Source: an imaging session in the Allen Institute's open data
# The neuron that moved the spout was probably an inhibitory cell listening to its neighbours

A mouse was given one neuron in its motor cortex with which to pull a water spout towards its mouth. It succeeded from the first trial. The experimenter wrote "licking neuron?" in the notes.

The cell turned out to be unusual in another way. When a laser fired excitatory neurons one site at a time, nine in ten of the active cells in the field gave no detectable excitatory response to any distant site. This cell answered to 37 of them. Eighteen other cells behaved in a similar way, and all nineteen came on together around the time the mouse earned its water. I call them collectors. They have the properties expected of somatostatin interneurons, although no marker confirms it. If that reading is right, the mouse was steering the spout with one of the cells that inhibit its own motor cortex.

## The circuit and the experiment

Layer 2/3 of motor cortex contains many sparsely firing excitatory neurons and a minority of inhibitory interneurons. Other work shows that the effect of one excitatory cell depends on who receives it. In mouse somatosensory cortex, a single spike can fire a parvalbumin interneuron but has little effect on other excitatory cells or on somatostatin cells (Jouhanneau and colleagues, Nature Communications, 2018). A burst is different. Synapses onto somatostatin cells grow stronger with each spike, so one bursting neuron can recruit them after a delay and thereby inhibit its neighbours (Obermayer and colleagues, Nature Communications, 2018).

This session comes from one five-month-old female mouse, in what was logged as its fifth session of the task. Two-photon imaging followed 312 clearly active cells, 150 µm deep in primary motor cortex, across about 900 by 450 µm. The light-gated channel ChRmine was directed to excitatory cells of the VGLUT2 lineage, together with a calcium indicator. A virus supplied a second indicator to neurons of any type, so interneurons should have been visible but not directly excitable by light. Response sizes below are changes in fluorescence as a percentage of baseline.

In the task, a tone began each trial, and activity in the chosen cell, the conditioned neuron, stepped the spout closer. The mouse had ten seconds to bring it within reach and was rewarded on 98 of 106 trials in 18 minutes. It sat head-fixed in a tube and could not run.

Before and after the task came a short rest and a 21-minute mapping block. In each block, 100 sites were flashed about 20 times each, for about 60 ms at a time. The targeted cell responded reliably at 96 sites, brightening by about 300%. About two thirds of the cells 10–20 µm from the beam responded too, so a "site" means one neuron and often a few immediate neighbours. Only cells more than 40 µm from the beam count below as receiving input.

## Nineteen cells receive almost all the detectable excitation

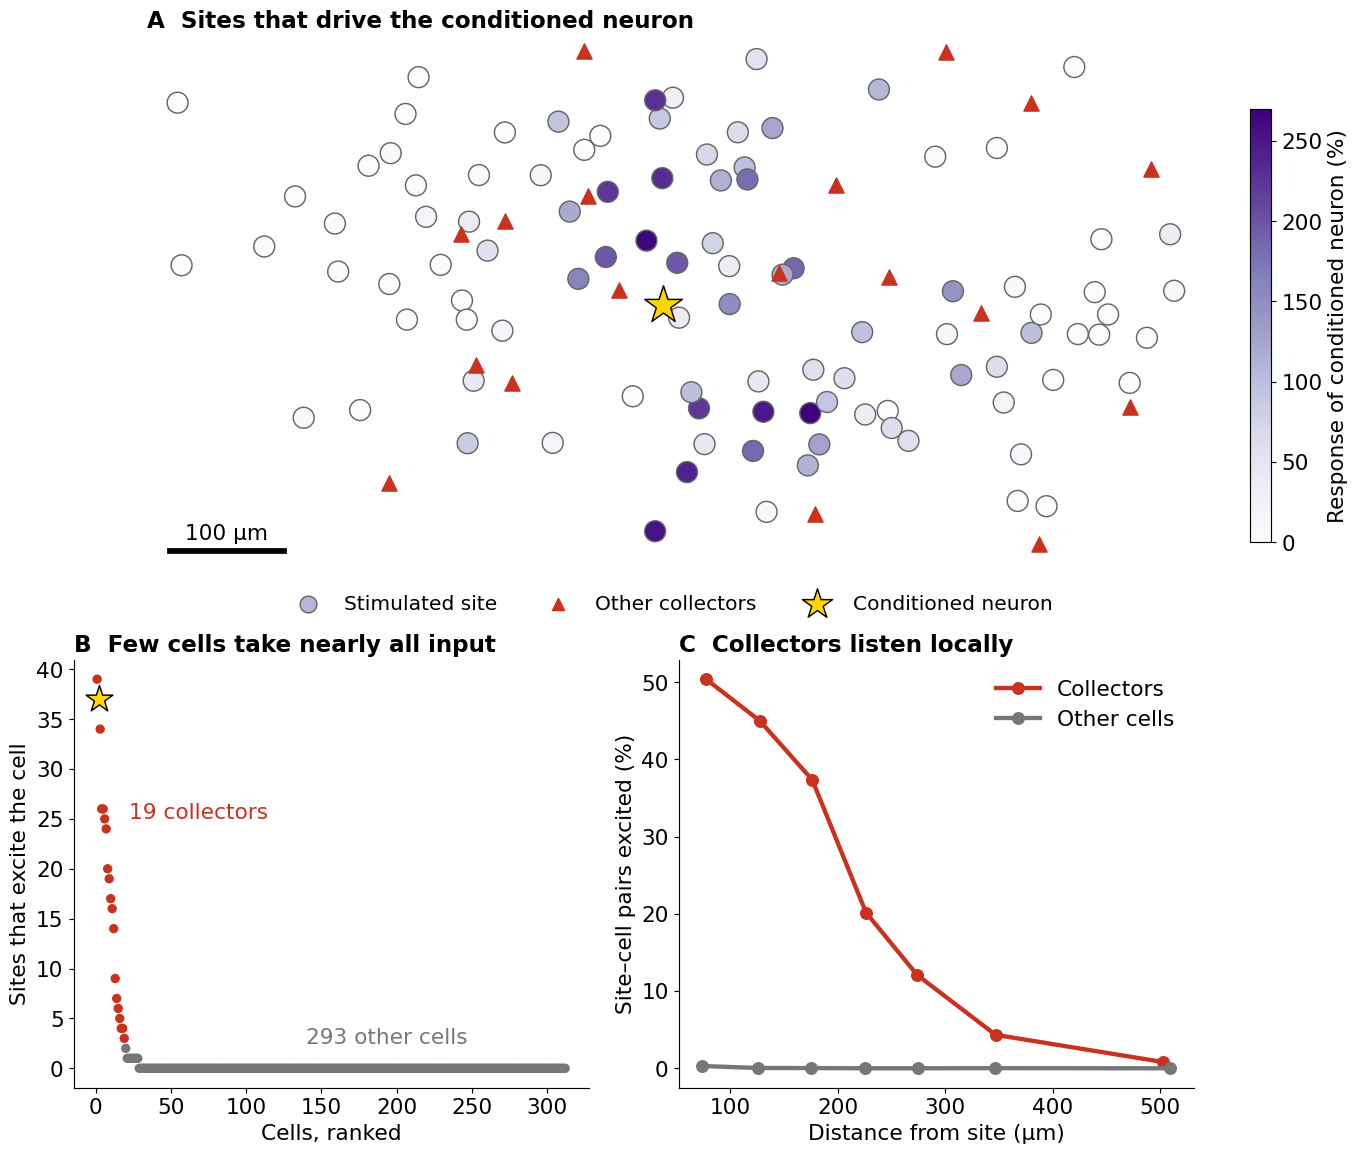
There were 345 cases in which a site excited a distant cell in both mapping blocks. Shuffling the identity of the sites produced no more than two or three. Of the 345, fully 335 ended on just 19 cells, 6% of the active population. These are the collectors, defined as cells excited by at least three sites. The typical collector answered to 17 sites, whereas 284 cells answered to none.

The sources were widespread: 84 of the 100 sites drove at least one collector. A collector responded to half of the sites within 100 µm, a fifth of those at 200–250 µm, and 4% of those at 300–400 µm. Within 200 µm, the rate was 43% for collectors and 0.1% for all other cells. Signal quality does not explain the gap, since other cells with equally clear signals also scored 0.1%.

The conditioned neuron had the second largest number of inputs in the field. Its ten best sites raised its fluorescence by about 240%, and the responses peaked at about four fifths of the height of its bursts in the task. A handful of excitatory cells could thus drive it nearly as hard as the behaviour did. During the first mapping block, the flashes kept it about as active on average as the task later would.

Calcium imaging reports spikes and misses small synaptic potentials, so the silent majority may well be connected to the stimulated cells. What sets collectors apart is that such a small input makes them fire.

## Collectors respond late, and the surrounding cells dim

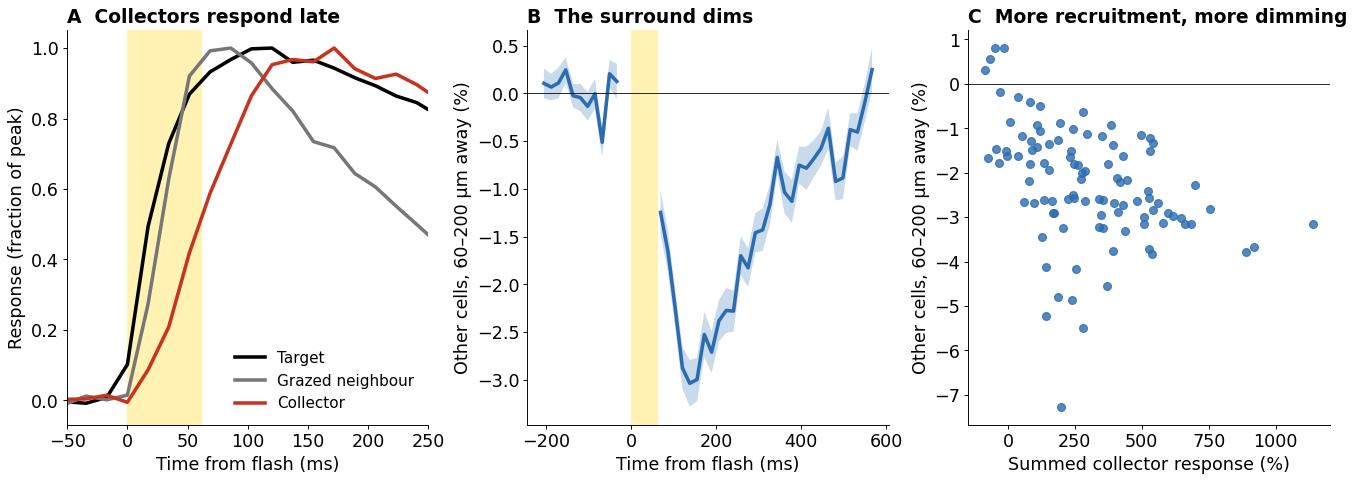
The simplest alternative is that collectors carry the light-gated channel and the beam struck their dendrites. Timing argues against it. Targets reached half of their response about 17 ms after the flash began, and neighbours weakly grazed by the beam took 23 ms. Collectors took 57 ms and went on rising after the light was off. Geometry argues against it too. The site nearest the conditioned neuron, 17 µm away, raised its fluorescence by only 38%, while a site about 160 µm away raised it by 280%. Two sites just 15 µm apart gave about 30% and 230%. It mattered greatly which cell the beam hit.

Meanwhile the rest of the neighbourhood became quieter. Other cells 60–200 µm from a site dimmed by 2.3% on average, compared with their response to remote flashes. This happened around 96 of the 100 sites. The dip was deepest at about 140 ms and had faded by about 550 ms. It was nine times larger in cell bodies than in the tissue around them.

The dimming tracked the collectors. The third of sites that recruited them least dimmed the surround by 1.5%, and the third that recruited them most dimmed it by 2.7%. Across sites the correlation was −0.48, and it survived allowance for the strength of the target's response and its place in the field. Among repeats at one site the correlation was only −0.09, and remote cells showed nearly the same, so that part may reflect fluctuations across the whole field.

Dense local input, delayed recruitment and suppression of the surround together match the somatostatin circuit known from other work. The delay would be the time a burst needs to strengthen its synapses. The identification is still an inference, and some observations fit it less well. One collector was itself a target and responded directly, so it is either excitatory or a blend of two overlapping cells. Flash-to-flash variation in a target's response barely predicted the collector's, possibly because the target's signal was saturated. And sites that recruited collectors poorly still caused some dimming, so unseen interneurons probably contribute.

## In the task, collectors act as one

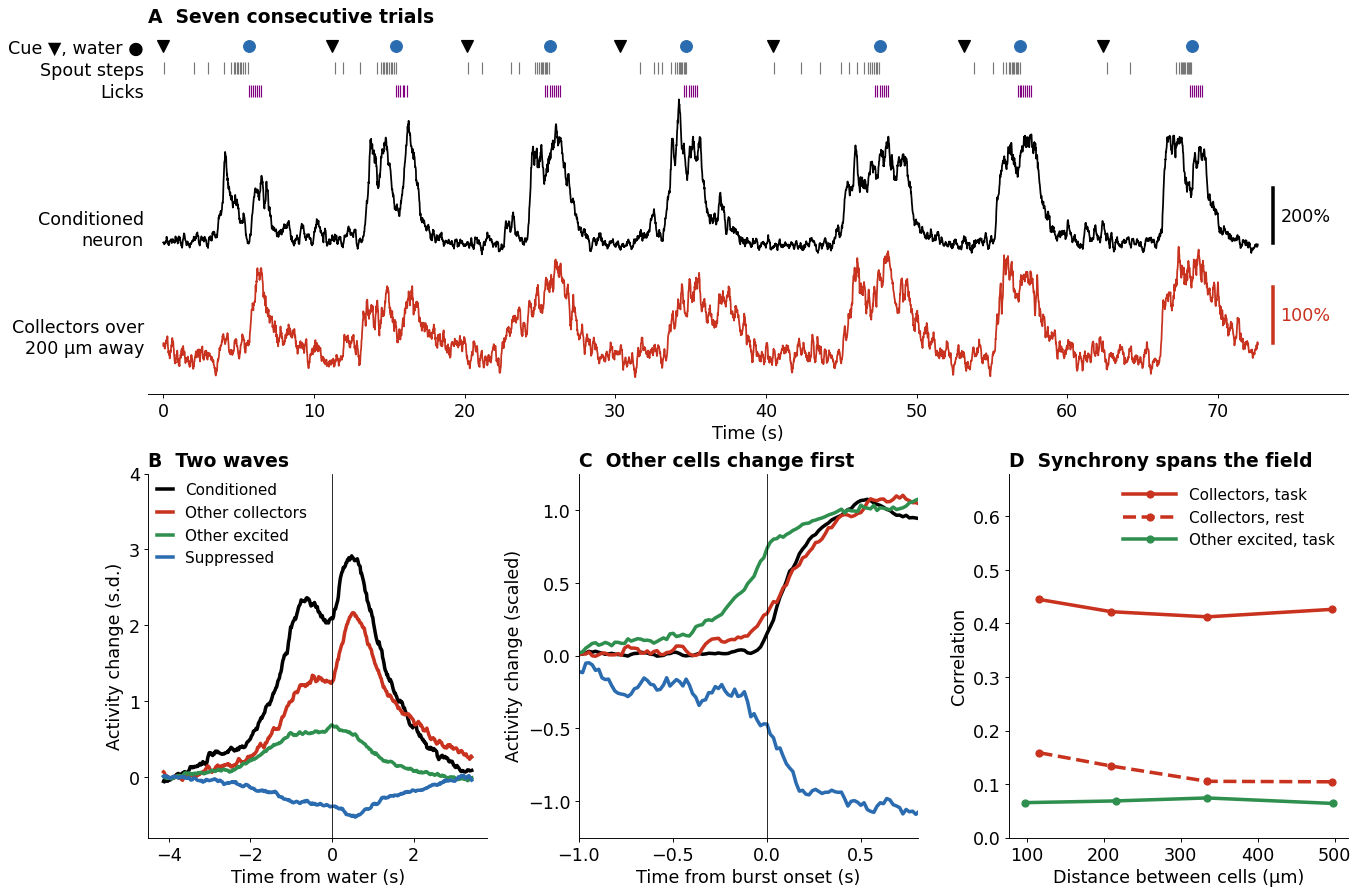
Collectors were identified by their response to light, yet that predicted their activity in behaviour. All 19 were excited around the time of reward, and none was suppressed. Of the other 293 cells, 30% were excited and 33% suppressed. Seven further collectors, too faint to be counted among the clearly active cells, were all excited as well. The agreement is therefore not a product of choosing active cells.

Collectors also rose and fell together from moment to moment. Their average correlation during the task was 0.45 for pairs within 200 µm and 0.43 for pairs more than 400 µm apart. Other task-excited cells correlated with one another at only 0.07, although the 19 most strongly excited of them reached 0.31. Much of the contrast thus reflects how strongly every collector was engaged. At rest the collectors loosened, to 0.16 for near pairs and 0.10 for distant ones. Background glow cannot account for the shared signal, because the tissue around collectors changed by only about 1% as much as their cell bodies did.

The conditioned neuron was therefore far from a private channel. Nine collectors lying more than 200 µm from it predicted 68% of the variance in its activity, in stretches of the task withheld from the prediction. All 293 non-collectors together did about the same, at 70%. Synchronized, action-locked activity has also been reported in identified somatostatin cells of motor cortex while mice learn to press a lever (Lee and colleagues, Nature Communications, 2026).

## Collectors pool their neighbours with little regard to tuning

One might expect the conditioned neuron to draw its input from cells that share its role. It did not. Of the 37 targets that drove it, 11 were excited around reward, 10 were suppressed and 16 were neither. That is close to the mix among all 100 targets, which was 29, 28 and 43. Across all collectors, a nearby target was an effective input 45% of the time if the task excited it, 46% if it was untuned and 36% if the task suppressed it. Any preference appears slight, although neighbours fired by the same flash would blur one.

Position mattered much more. Collectors within 200 µm of each other had similar maps of effective sites, with a correlation of 0.44. For those more than 400 µm apart the figure was −0.18. Distant collectors thus listen to different neighbours and still do the same thing in the task.

They were not simply reporting the average activity around them. Excited and suppressed cells cancelled, so the summed fluorescence of the non-collectors changed by about 2% or less around reward, while that of the collectors nearly doubled. Among the conditioned neuron's own inputs, the net rise came from just three strongly active cells. One possibility is that collectors follow the few neighbours that burst hardest, as synapses that strengthen with each spike would favour. Another is a common input from outside the field, such as an arousal signal carried by acetylcholine. This session cannot separate the two.

## Other excited cells rise just before the collectors

After the easy opening trials, the conditioned neuron did not simply answer the tone. It stayed quiet for a variable time, a median of 2.7 s, and then burst abruptly. The apparatus moved the spout with a lag of about half a second, and typically 11 of the 13 steps came after the burst began. The tongue first touched the spout about 1.7 s after burst onset. On five of the seven trials that timed out, the burst never came.

The conditioned neuron and its fellow collectors rose at the same moment. The 89 other task-excited cells, taken together, reached half of their rise in fluorescence about 0.2 s earlier. Part of that gap probably belongs to the calcium signal. After a flash, it decayed over about 0.45 s in collectors and under 0.3 s in other cells with responses of similar size, and a slower signal also takes longer to build. Allowing for this leaves a lead of roughly 0.1 s. The order fits excitatory cells building up first and then recruiting the cells that pool them, but a shared input could produce it too.

The suppressed cells fell at about the time the collectors rose. Their slight apparent lead disappears with the same allowance, so timing cannot tell whether collectors start that suppression or only accompany it.

A second, larger wave passed through the collectors as the mouse drank, peaking about half a second after the water arrived. By then about half of the other excited cells were already declining. Licking may be enough to start this wave: collectors also brightened, less strongly, in 22 of 24 licking bouts that earned nothing, most of them early in the session.

So the note "licking neuron?" was partly right. The cell fires with licking, but its useful burst comes well before any contact. My guess is that the mouse produced that burst with a movement, perhaps reaching with its tongue for a spout still out of range. Only tongue contacts were available here, so movement, effort and arousal cannot be told apart.

## A harder task drew out a longer burst

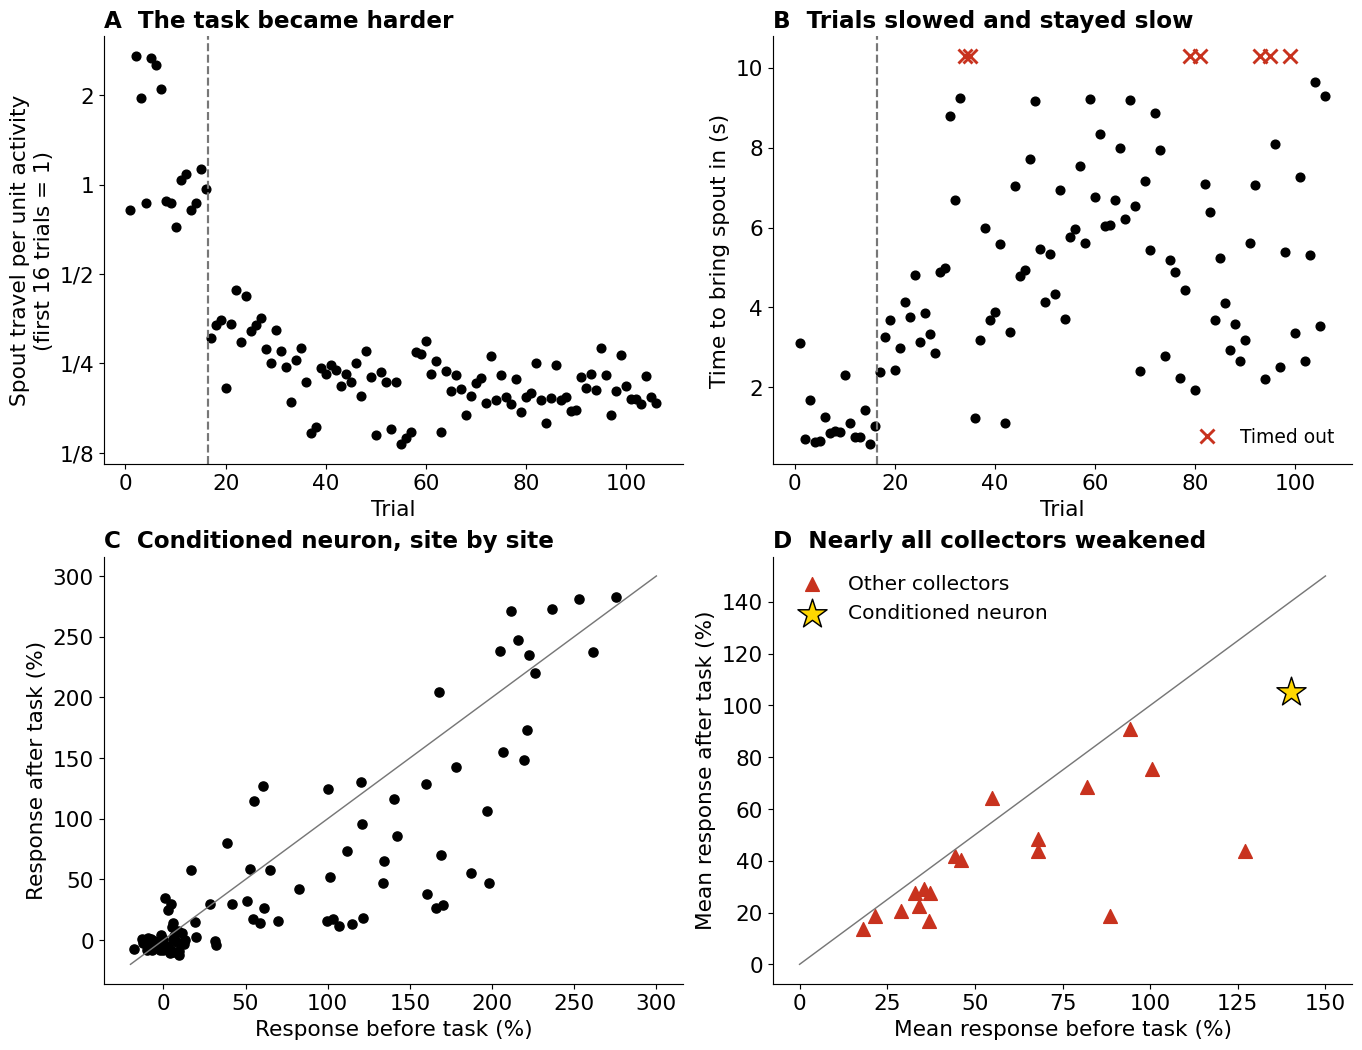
For the first 16 trials the spout arrived in a median of 0.9 s, and every trial was rewarded. On trial 17, the distance it travelled per unit of activity dropped abruptly to about a third. It later settled near a fifth. The records do not mention this, but it looks like a deliberate change to a task that had proved too easy. From then on the spout took a median of 5.0 s, and 82 of 90 trials were rewarded. The slowing should not be read simply as a failure of the circuit, although long waits before the burst added to it.

The conditioned neuron now stayed strongly active for about three seconds around each reward instead of two. Its activity in the 1.5 s before water more than doubled, from 87% to 199% above baseline. That could pass for learning, but three things argue otherwise. The increase was complete on the very first hard trial. Nearly all the other collectors increased as well. And the cell's activity averaged over whole trials did not rise: it was 98% above baseline before the change and 80% after, with no upward trend over the remaining trials.

A slower spout forces any successful trial to contain more activity before reward. The most economical account is that the mouse kept up an action it already had until the spout arrived. In the published version of this task, the conditioned neuron is chosen for weak task tuning, and its activity grows over tens of trials, more than that of its neighbours (Daie and colleagues, bioRxiv, 2026). This cell was strongly engaged from the outset and showed no such growth.

## The conditioned neuron's inputs were no stronger after the task

After 98 rewards, the conditioned neuron answered to largely the same sites as before. Its two input maps correlated at 0.85. Its responses were, however, 25% smaller. Of 49 sites that were effective when both blocks are taken together, 15 weakened clearly and only two strengthened.

The decline was not special to this cell. Eighteen of the 19 collectors weakened, and the median loss among the unconditioned ones was 24%. Targets that had fired together with the conditioned neuron during the task fared no better than the rest; the correlation between co-activity and change was 0.04. Instead, a site that lost its hold on the conditioned neuron tended to lose its hold on other collectors too, with a correlation of 0.56.

That pattern points to a change at the stimulated end. The targets' own responses fell by 14%, and a facilitating synapse would magnify the loss of a few spikes. The summed response of the other collectors had already fallen by about a fifth during the first block, before any reward. A slight shift of focus could be responsible, or fatigue of the light-gated channel, which the imaging laser may have worsened because it was accidentally set to 980 nm. Against this, the conditioned neuron's own responses were steady within each block and dropped only between them, and the loss at each site barely followed the loss in its target. A real, general weakening of these synapses, or a change in the mouse's state after drinking, remains possible.

## What this session adds

In this one mouse, the output of a few excitatory cells was visible almost entirely as strong firing in a small set of collectors and faint suppression nearly everywhere else nearby. The same collectors formed a synchronized group during behaviour, following the other task-excited cells by roughly a tenth of a second. That they are somatostatin interneurons is the best guess, and a genetic label would settle it. All distances rest on a scale inferred from the size of the cell bodies; the logged calibration would double them without changing any comparison.

The result may also help explain why the mouse succeeded at once, along with the generous opening setting of the spout. The conditioned neuron belonged to a group that fired together with licking from the first trials. My guess is that the mouse never had to find one particular neuron, and only had to repeat an action that turned on the whole group.

